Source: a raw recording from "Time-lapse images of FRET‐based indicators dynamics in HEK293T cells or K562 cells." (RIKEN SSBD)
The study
FRET-based indicators are tested for reporting binding between clustered protocadherins, adhesion proteins involved in neuronal self-recognition, on neighbouring cells. Original and optimized linkers, and matched and mismatched protocadherin pairs, are compared.

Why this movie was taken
It is one of many one-minute acceptor-photobleaching recordings, here the matched γB2/γB2 pair with optimized linkers. Two separately transfected live HEK293T populations were mixed and imaged 24 h later: one expresses mouse γB2 with the donor mTurquoise2 in EC1, the other γB2 with the acceptor Venus in EC5; both lack the intracellular domain. Top, cyan: donor (405 nm excitation). Bottom, yellow: Venus excited directly at 515 nm, not a FRET channel. Both panels show the same 27.6 x 7.2 µm field at a cell-cell contact, one confocal plane. 60 frames, about 1.04 s apart, 0 to 61.2 s. Between frames 10 (9.3 s) and 11 (10.5 s) a 515 nm pulse was aimed at an undrawn 2.8 µm circle, about 26% from the left and 54% from the top of each panel. Smoothed, enlarged 3x, fixed contrast per channel; no drift or fading correction; brightest donor pixels saturate. No printed clock or scale bar.

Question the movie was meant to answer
Do donor and acceptor signals at the contact change after the pulse, and if so where and for how long?

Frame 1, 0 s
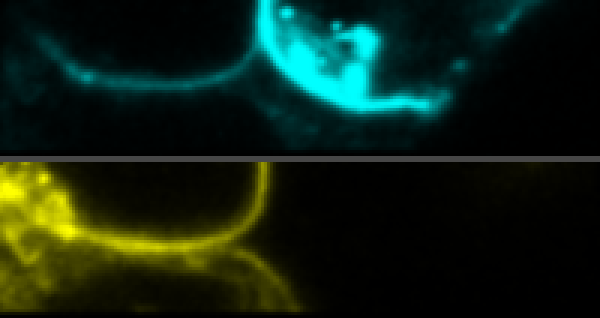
Clustered protocadherins let neurons recognise self: in other work, matching isoforms on facing membranes bind in trans through antiparallel EC1-EC4 domains. This HEK293T mixture tests such binding with γB2 on both sides. When the proteins pair, mTurquoise2 in EC1 should lie close enough to Venus in a partner's EC5 to pass energy to it, dimming the donor. Destroying Venus should then release, or dequench, the donor, while unbleached Venus-γB2 could re-enter only as far as the molecules move along the membrane.

Before the pulse, both fusion proteins line the curved junction, and the target falls on its lowest stretch. Donor-γB2 is faint there and Venus-γB2 stronger; quenching may contribute, but low donor expression or few molecules could look the same. The donor line is unlikely to be mostly Venus bleed-through, because the Venus-rich interior at the left end is almost dark in the donor channel. The neighbouring donor cell holds abundant mTurquoise2-γB2 at its edge and in internal membranes, probably secretory compartments; its saturated parts cannot report increases. A Venus-containing cell lies below. Which cell supplies each fusion along the target is unclear, and colocalisation at this resolution does not prove binding.

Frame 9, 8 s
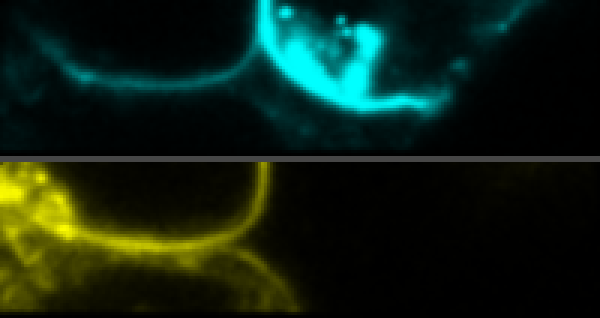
The contact is at or near steady state before the pulse: donor-γB2 and Venus-γB2 keep the same distribution along the curved junction, and the target stretch shows neither a sustained donor rise nor a local loss of Venus. This stillness does not mean the molecules are fixed, because γB2 could diffuse or exchange between bound and free states without altering the average signal. Venus looks slightly dimmer along the junction and in the left-hand interior by 8 s, probably from slow bleaching by the imaging light, so a later loss must be sharper and confined to the target to be credited to the pulse.

Inside the donor cell, the membranes carrying mTurquoise2-γB2 are still moving. A small punctum shifts beside the saturated compartment, and the short arm next to it changes shape, probably through vesicle transport or movement through the confocal plane. These rearrangements lie away from the target and say nothing about binding.

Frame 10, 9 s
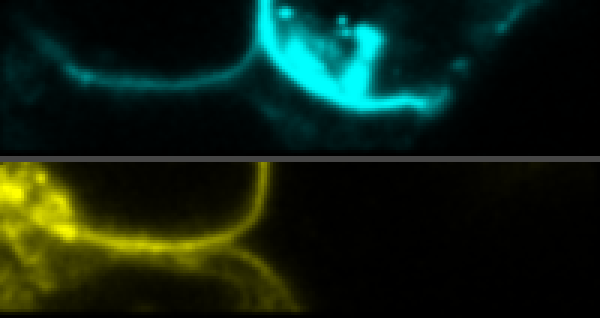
The contact does not visibly change in this last second before the pulse. Donor-γB2 still lines the target stretch faintly and Venus-γB2 more strongly, with no step in either signal beyond frame-to-frame flicker. Any trans pairing is therefore either stable or balanced by equal binding and release, and this frame serves as the baseline. A donor gain in the next frame, confined to the stretch that loses Venus, would be hard to put down to a trend already under way.

In the donor cell, mTurquoise2-γB2 membranes keep shifting slightly: the small punctum sits a little differently beside the bright arm, and faint spots in the dim region beneath the saturated edge are rearranged. Small vesicle movements or noise in so weak a signal could explain this. Because these changes lie outside the target and precede the pulse, similar ones later should not be read as a response to it.

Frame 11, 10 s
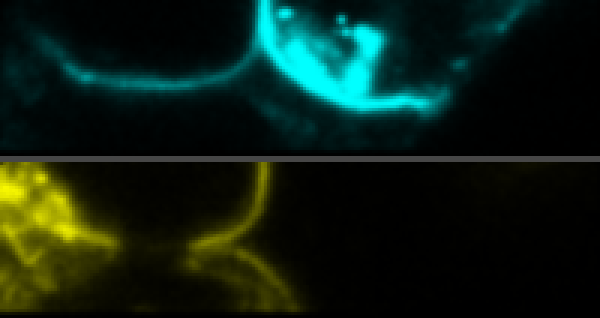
The pulse removes the energy acceptor and the donor responds at once: most Venus on γB2 in the target has lost its fluorescence, and mTurquoise2-γB2 along the same stretch brightens by about 30%, far above its earlier flicker of about 2%. The contact just beyond the gap changes by only a few percent, so this is the local dequenching expected if many donors had been passing energy to Venus. Each cell population makes only one of the two fusions, which points to closeness across the contact, though crowding of unpaired molecules could add to it.

Venus drops to about a tenth along 3.5 µm of contact, slightly more than the aimed circle, and the weaker Venus signal just beneath, in the lower cell, goes too. Donor signal hardly rises there, so bleached Venus turning into a donor-like form is unlikely to explain the gain. Direct activation of the donor by the pulse could contribute: other cyan proteins gain 10-15% under yellow-protein excitation (PMC3072413). The unbroken, brighter donor line argues against the membranes separating. The gap's edges are fairly abrupt, so little unbleached Venus-γB2 has moved in yet, while the flanks lose 10-20%, probably to stray pulse light.

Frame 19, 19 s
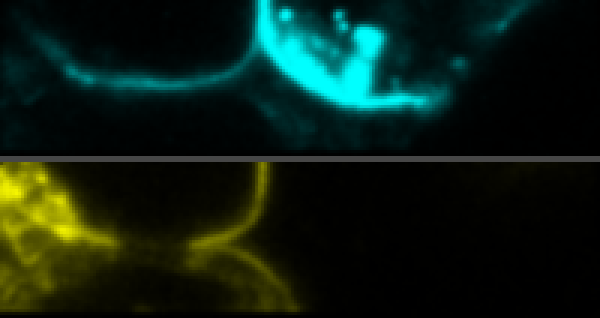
Donor-γB2 stays released from quenching while Venus-γB2 at the junction exchanges slowly. Through 19 s the donor on the bleached stretch holds about 30% above its pre-pulse level, and the Venus gap is still about 3.5 µm wide, with its edges in the same places. A lasting donor gain is what acceptor loss predicts when little fresh Venus arrives. Freely diffusing membrane proteins would probably have blurred and partly filled such a gap by now, so much of this Venus-γB2 seems to be held in place. Trans pairing could do that, and γB2 ectodomains also join in cis in solution (PMC5106212), but crowding or other restraint could too.

A faint, diffuse Venus haze has returned mostly just beneath the contact, from about a fifth to a third of its starting level, probably as mobile internal membranes of the lower cell mix.

In the donor cell, paired puncta and the bright arm keep changing shape, and a small bud-like spot appears at the saturated edge by 18-19 s, consistent with ongoing membrane traffic unrelated to the pulse.

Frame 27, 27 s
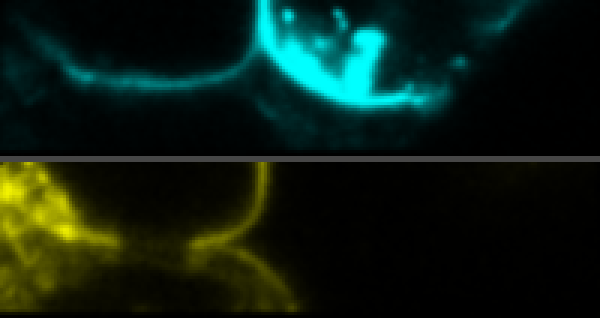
Venus-γB2 on the junction is still barely exchanging, and the donor response lasts with it: 17 s after the pulse, the gap keeps its 3.5 µm width and clear edges, and donor-γB2 across it remains about 30% brighter than before. With little acceptor returning, dequenched donor should stay bright, so this plateau supports FRET loss. The haze beneath the contact has grown little since 19 s, so a small mobile pool, probably in the lower cell, may have re-equilibrated early while most junctional γB2 stayed restrained. Trans pairing or cis assembly could hold it, but this movie cannot separate them from other barriers.

In the donor cell, the bud-like spot lifts off the saturated edge at 20 s, lies closer to it again at 21 s and is gone by 22 s, so a vesicle may have left focus or rejoined the edge. Another spot, visible a little farther along from 22 s, approaches and touches the edge by 27 s; fusion is not shown.

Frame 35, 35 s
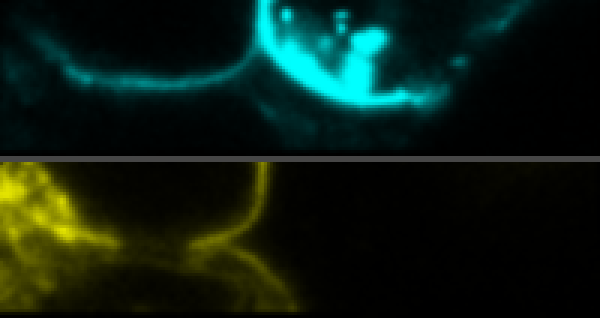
Venus-γB2 in the junction remains largely immobile: 25 s after the pulse, the gap is still about 3.5 µm wide with its ends in the same places. Beneath it, the lower cell's weaker Venus signal has crept up to about 40% of its starting level, as expected if a mobile pool there is still mixing. This contrast suggests that restraint is stronger at the contact, without showing that trans pairing causes it.

Donor-γB2 across the gap is still about 30% brighter than before the pulse. The dequenching has neither grown nor reversed clearly, consistent with acceptor that has not returned.

In the donor cell, the spot that reached the saturated edge merges into a bump by 28 s and stays there, so docking or fusion is possible but unresolved. The bright arm leans over and narrows below its head by 34-35 s. This could be membrane tubule remodelling or early fission, but the head remains attached.

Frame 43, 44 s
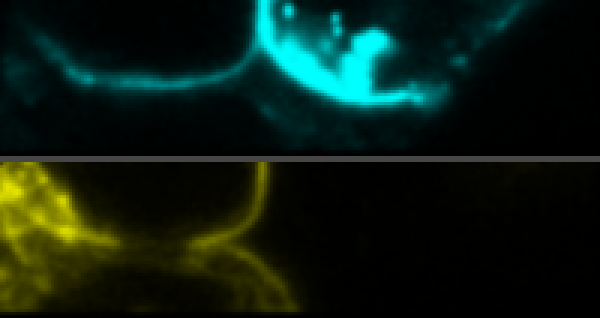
Venus-γB2 on the junction is still hardly exchanging. Now 34 s after the pulse, the gap keeps its 3.5 µm width and its ends have not crept inward, so any mobile junctional fraction is small or moves much more slowly than free membrane protein. The flanks and the left-hand interior are slightly dimmer than at 35 s, probably from continued imaging bleaching, which shrinks the contrast of the gap without any real refilling.

Donor-γB2 stays about 30% brighter across the gap than before the pulse. The gain began in the same frame as the acceptor loss and has lasted as long, so a donor that had never been quenched no longer fits well.

In the donor cell, the paired puncta tilt by 38-39 s and swing back by 44 s without separating, so they may be tethered or two lobes of one compartment. The bright arm's neck is thicker again by 44 s, making early fission less likely; reversible bending or a shift through focus fits better.

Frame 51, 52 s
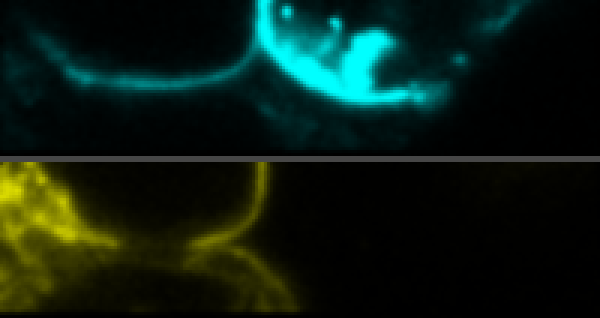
Venus-γB2 at the contact remains restrained: 42 s after the pulse, the gap's ends are where they were at 44 s, and the weak haze beneath has not developed into a junctional line. A slower mobile fraction would by now be expected to blunt the ends or narrow the gap. Most of the pool therefore seems held over this minute, whether by trans pairing, cis assembly or another barrier.

Donor-γB2 across the gap is still about a third brighter than before the pulse. A slight further rise since 44 s is near flicker and the far-side flank shows a similar one, so it is not a new response of the target. Donor release, like acceptor loss, shows no sign of reversal.

In the donor cell, a faint strand becomes clearer from about 48 s between the paired puncta and the saturated edge, and by 52 s the pair looks like one spot at its tip. This favours lobes on one compartment, perhaps a thin tubule, though rotation through the focal plane could also merge them.

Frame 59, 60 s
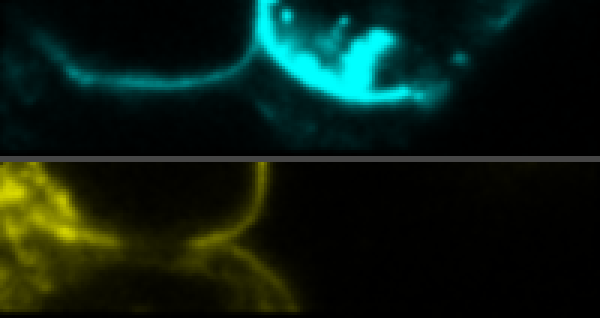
Venus-γB2 at the contact stays restrained to the end: 50 s after the pulse, the gap is still about 3.5 µm wide and its ends have hardly moved, with only weak haze between and beneath them. Both constructs lack the intracellular domain, so anchoring of γB2's own tail to the cytoskeleton is an unlikely cause. That makes extracellular trans or cis assembly more plausible; the relative γB4 without its intracellular domain forms ordered arrays between HEK293 cells (PMC11830823). Crowding remains possible.

Donor-γB2 across the gap is still about a third brighter than before the pulse. Acceptor loss and donor gain are therefore both local and both last through the recording, as trans proximity predicts. A mismatched pair would be needed to tell matched binding from chance closeness or direct activation of the donor.

In the donor cell, the spot tilts toward the bright arm and lengthens by 60 s while its faint strand blurs, consistent with a flexible tubule or movement through focus. The cell's lower edge now lies about 0.4 µm inside its starting place, a slow retraction or shift that began before the pulse.

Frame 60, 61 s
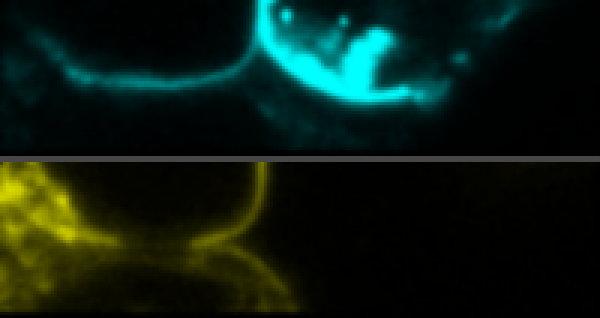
The system shows no new response in this last second. Venus-γB2 still leaves a gap of about 3.5 µm in the junction 51 s after the pulse, and donor-γB2 across it is still about a third brighter than before. Both halves of the answer therefore agree: acceptor loss and donor gain at the target are immediate, local and last to the end. This is what trans-paired γB2 would be expected to show, with an apparent transfer efficiency of roughly a quarter, although some of the gain could be direct activation of the donor by the pulse. The persistent gap adds that most junctional Venus-γB2 exchanges little over this minute, which restraint by pairing could explain but does not prove.

In the donor cell, the spot that was lengthened at 60 s is rounder again, and its link to the faint membrane below is less distinct. A flexible tubule leaving the focal plane could explain this as well as a separating vesicle, and the recording ends before either is resolved.

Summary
Clustered γB2 on facing membranes can bind in trans, as shown in other work (PMC5106212), which should bring mTurquoise2 near Venus. From 0 to 9 s, both fusions line the curved contact in a steady distribution. By the first post-pulse frame (10.5 s), Venus fluorescence falls to about a tenth along 3.5 µm of contact, and donor-γB2 on the same stretch brightens by about 30%. The donor gain lasts, reaching about a third above baseline by 61 s, while the contact beyond the gap changes by only a few percent. This is the signature of donor released from Venus across the junction. A weak Venus haze returns beneath the contact, mostly by 19 s, probably from a mobile pool in the lower cell, but the gap's ends hardly move through 61 s. Most junctional Venus-γB2 therefore exchanges little over 51 s. Trans pairing or cis assembly could restrain it, as could crowding; both constructs lack the intracellular domain, so anchoring through γB2's own tail is unlikely. Meanwhile, the donor cell keeps remodelling its mTurquoise2-γB2 membranes and its lower edge draws back about 0.4 µm, both under way before the pulse.

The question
Yes, both signals change, at the target and for the rest of the recording. Venus-γB2 fluorescence disappears in and just beneath the target between 9 and 10 s, and the junctional gap keeps its width and edges to 61 s. The flanks lose 10-20% at the pulse, probably to stray light, and then fade with the left-hand interior. mTurquoise2-γB2 in the target rises by about 30% in the same frame, against flicker of about 2%, and does not fall back. The gain covers the same stretch as the Venus loss, and donor signal just beneath the contact, where Venus is also bleached, hardly rises, so conversion of Venus to a donor-like form is not the main cause. Apparent transfer efficiency is roughly a quarter. Direct activation of the donor by the pulse could add to it, as other cyan proteins gain 10-15% this way (PMC3072413). With similar Venus loss, two recordings with the original linkers gain 17-19%, less than the 26-51% of four with optimized linkers including this one, so that effect is unlikely to explain the whole gain. The movie supports trans closeness of matched γB2; the mismatched pair is needed to show that it depends on matched binding.

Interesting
1. Venus-γB2 beneath the contact recovers from about a fifth to a third of its starting level by 19 s and to about 40% by 35 s, while the junctional gap persists. The lower cell may hold a mobile internal pool beside a restrained junctional one. Moderately sure; a fainter haze also returns above the contact, so light from other planes contributes. Bleach contact, free surface and interior separately, using trans-binding mutants and a surface-only label.

2. Venus-γB2 is stronger along the curved contact than on the lower cell's edge where it diverges from the junction. Binding could concentrate γB2 at contacts, but overlapping membranes or a different source cell would look similar. Low confidence. Normalise to a membrane dye, identify each cell with a cytosolic marker, and compare binding mutants.

3. The donor cell's bright arm bends and changes width over the minute, and a nearby spot sometimes appears tethered by a faint strand (clearest at 52 s). This suggests flexible secretory or endocytic tubules carrying γB2. Remodelling is likely; compartment identity is unknown, and focal shifts could contribute. Use fast volume imaging with Golgi and endosome markers, and depolymerise microtubules.

